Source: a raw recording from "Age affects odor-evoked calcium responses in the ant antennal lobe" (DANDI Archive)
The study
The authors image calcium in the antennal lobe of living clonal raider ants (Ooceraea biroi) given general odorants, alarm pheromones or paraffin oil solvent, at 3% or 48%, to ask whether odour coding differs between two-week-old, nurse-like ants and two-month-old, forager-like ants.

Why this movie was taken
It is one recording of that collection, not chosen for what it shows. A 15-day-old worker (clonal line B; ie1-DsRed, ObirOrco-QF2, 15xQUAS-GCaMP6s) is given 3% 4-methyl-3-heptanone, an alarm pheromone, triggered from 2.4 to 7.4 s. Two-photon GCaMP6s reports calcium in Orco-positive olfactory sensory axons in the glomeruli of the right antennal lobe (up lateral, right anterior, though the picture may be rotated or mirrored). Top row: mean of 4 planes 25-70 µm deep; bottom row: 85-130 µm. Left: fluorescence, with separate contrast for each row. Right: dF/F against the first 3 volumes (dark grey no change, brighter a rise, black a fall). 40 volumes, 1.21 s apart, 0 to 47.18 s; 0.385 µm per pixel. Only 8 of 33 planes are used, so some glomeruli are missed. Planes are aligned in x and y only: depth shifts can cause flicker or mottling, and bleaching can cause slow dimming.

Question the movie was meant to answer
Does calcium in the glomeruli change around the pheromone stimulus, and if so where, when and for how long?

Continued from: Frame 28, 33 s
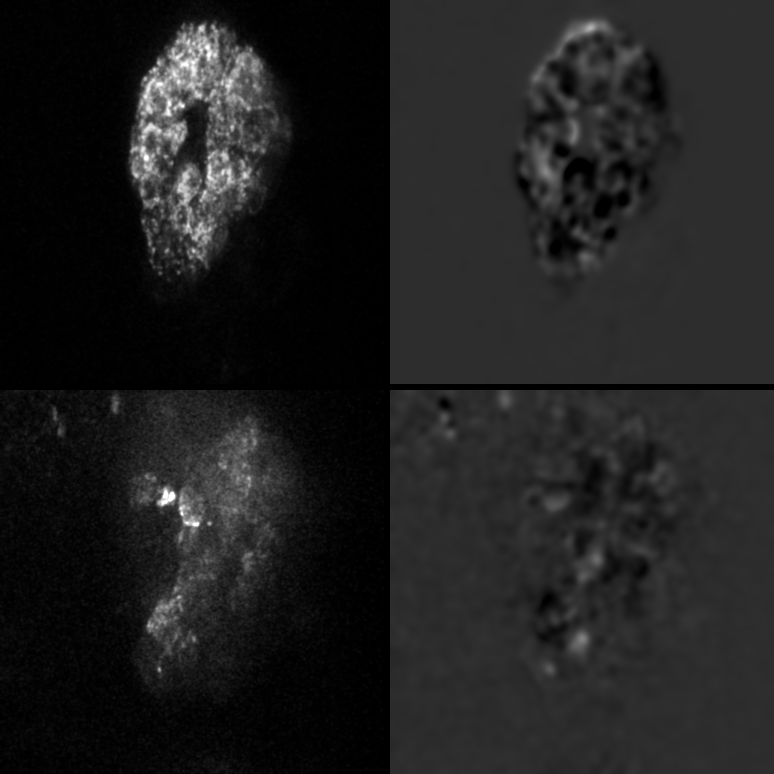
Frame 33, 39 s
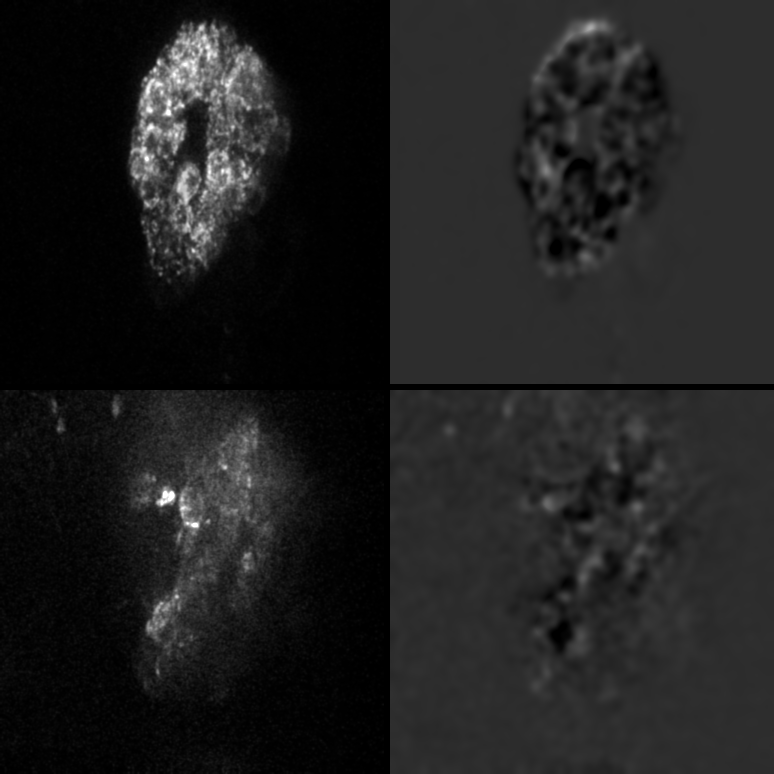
The small group of deep sensory terminals beside the cluster has lost most of its raised calcium signal about 31 s after the trigger ended, leaving a faint patch in the same place, little more than 10% above baseline. The decline was uneven: its GCaMP6s signal held at about 25% to 35 s, dropped at 36 s, partly recovered at 38 s and weakened again. Fading input from these axons, probably as pheromone clears or the receptors adapt, would fit. The cluster's black patch grew and deepened beside the group from 35 s, and the cluster now shows a more compact, rounded outline in raw fluorescence, so sampling may contribute. Yet the group partly recovered at 38 s while that patch was still dark, so the patch does not simply set its level.

The mid-lobe spot also dimmed into a thin streak, leaving late activation there unproven. The small round glomerulus across the lobe looks sharper in raw fluorescence, with only a weak dF/F rise since about 36 s, so a depth shift is likelier than a second response. The shallower glomeruli show no convincing new activity.

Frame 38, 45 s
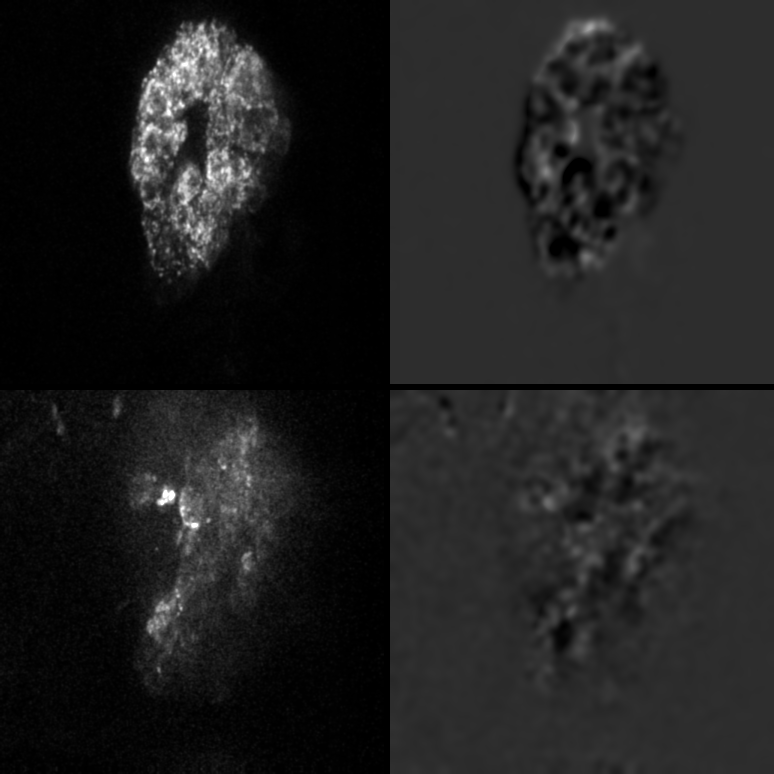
The small group of deep sensory terminals beside the cluster is back to a faint calcium signal about 37 s after the trigger ended, but it did not decline steadily. Its GCaMP6s signal rose again at 40 s, to nearly a quarter above baseline, stayed visible at 41 s, weakened at 42 s and has been low since, with a slight upturn at 44 s. These swings are little larger than those before the response, and the rise at 40 s came while the cluster's black patch was still deep, so they may be sampling flicker on a slowly fading signal and not fresh activation. The lower late peaks fit a response slowly running down as pheromone clears or the sensory neurons adapt, although recovery to baseline is not established.

The brain is still moving: from 42 s structures outside the lobe paired black with bright, and a thin bright-dark edge formed near the small round glomerulus, so its weak rise is probably displacement. The mid-lobe spot has not recovered, and the shallower glomeruli show shifting dark crescents but no sustained new activity.

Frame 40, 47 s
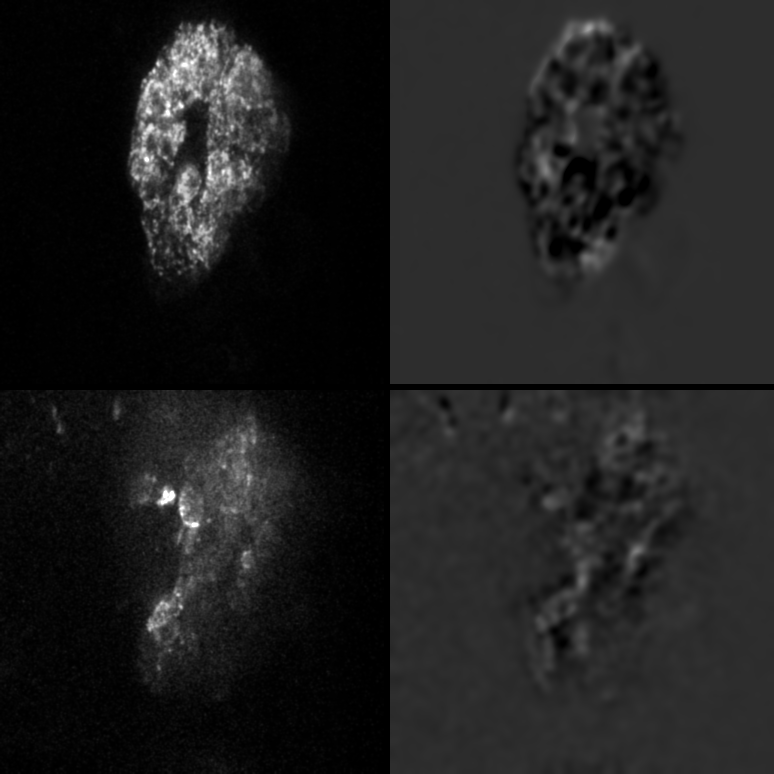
The small group of deep sensory terminals beside the cluster stays only faintly above baseline about 40 s after the trigger ended, with no further rebound, so its response has probably mostly run down. At about 10%, it is within the range seen before the response but still above the resting volumes at 0 and 4 s, whose outlines look most similar, so full recovery is not shown. The brain is still moving, too: by 46 s the cluster gained a sharper rim, with thin bright arcs around its black patch. At 47 s the structures outside the lobe pair black with bright more strongly. The edge beside the small round glomerulus weakened and returned within two volumes, too fast for GCaMP6s decay and regrowth to be likely.

In the shallower planes, the patch near the active group brightened as dark crescents merged nearby, again favouring displacement over late activation.

Overall, the movie supports one compact, strong deep response, distinct from about 6 s, held near its peak from 8 to 24 s, reduced by more than half by 27 s, and weakly visible until about 41 s. Residual pheromone or continued firing probably prolonged it, but depth offsets make its exact size and end uncertain, and weaker or unsampled glomeruli may also have responded.

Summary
Orco-positive sensory axons carry odour signals from the antenna into glomeruli, where spikes let calcium into their terminals; GCaMP6s reports that calcium. In insects generally, each glomerulus collects axons sharing a receptor type. Before the trigger at 2.4 s, no glomerulus was convincingly active. One small group of deep terminals, about 10 µm across, beside the cluster near the lobe's narrow end, became distinct by about 6 s and strong by 8 s. It held at roughly 60-85% above baseline to 24 s, fell to about 30% by 27 s, stayed near there to 35 s, and was about 10% at 47 s. Residual pheromone or continued firing probably prolonged it.

Meanwhile the brain kept shifting in depth, so small changes in level are unreliable. Two comparisons favour a real response. Shallow outlines are alike at 1 and 8 s, yet the group is at rest at 1 s and strong at 8 s. They are also alike at 4, 24, 33 and 47 s, yet the group is at rest at 4 s, strong at 24 s, weaker at 33 s and faint at 47 s.

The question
Yes, for one site. Calcium rises in one small deep terminal group, shown best at 8 and 24 s against rest at 1 and 4 s. The rise began during the pulse, stayed high for about 17 s after it ended and remained weakly visible for roughly 30 s; depth shifts make its exact onset, size and end uncertain. Weaker rises are unproven: one across the lobe, about 20% from 7 to 17 s, and one mid-lobe, up to about 40% from 17 s. The shallower glomeruli show no convincing response: their dark patches fit displacement, not inhibition. A second trial of the same pheromone in this ant also raised calcium in deep terminals near the narrow end, though over a broader area; ethanol in this ant and solvent in an older ant raised none there. That supports an odour-driven response, but two other young ants given the pheromone showed no such stable hotspot in the sampled planes, and this ant has no solvent trial among the recordings compared. Glomeruli between the planes may have responded unseen.

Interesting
1. The deep terminals stayed active long after the pulse, as they also did in the ant's other pheromone trial. Lingering odour, continued receptor neuron firing or slow calcium clearance could explain this. I am fairly sure the activity is prolonged, but not of the cause. Measuring odour at the antenna and recording sensory spikes, with full-depth tracking, would separate these.

2. Some shallow glomeruli have bright rims and dim centres (8 s). Sensory terminals may concentrate in an outer layer, as in the honeybee (PMC4148592), leaving the centre to other neurites. I am moderately sure of the pattern, less of its meaning, because an oblique optical section could contribute. Co-labelling sensory, projection and local neurons in fixed lobes would test it.

3. The brain seems to revisit similar depth positions: 1 and 8 s resemble each other, as do 0 and 4 s, and from 24 s it stays near the second position. Muscle contraction or haemolymph pumping could move it, and the shift near 4 s might be a startle. I am fairly sure of movement, but unsure of its cause. Filming the body during pheromone and solvent trials would test this.

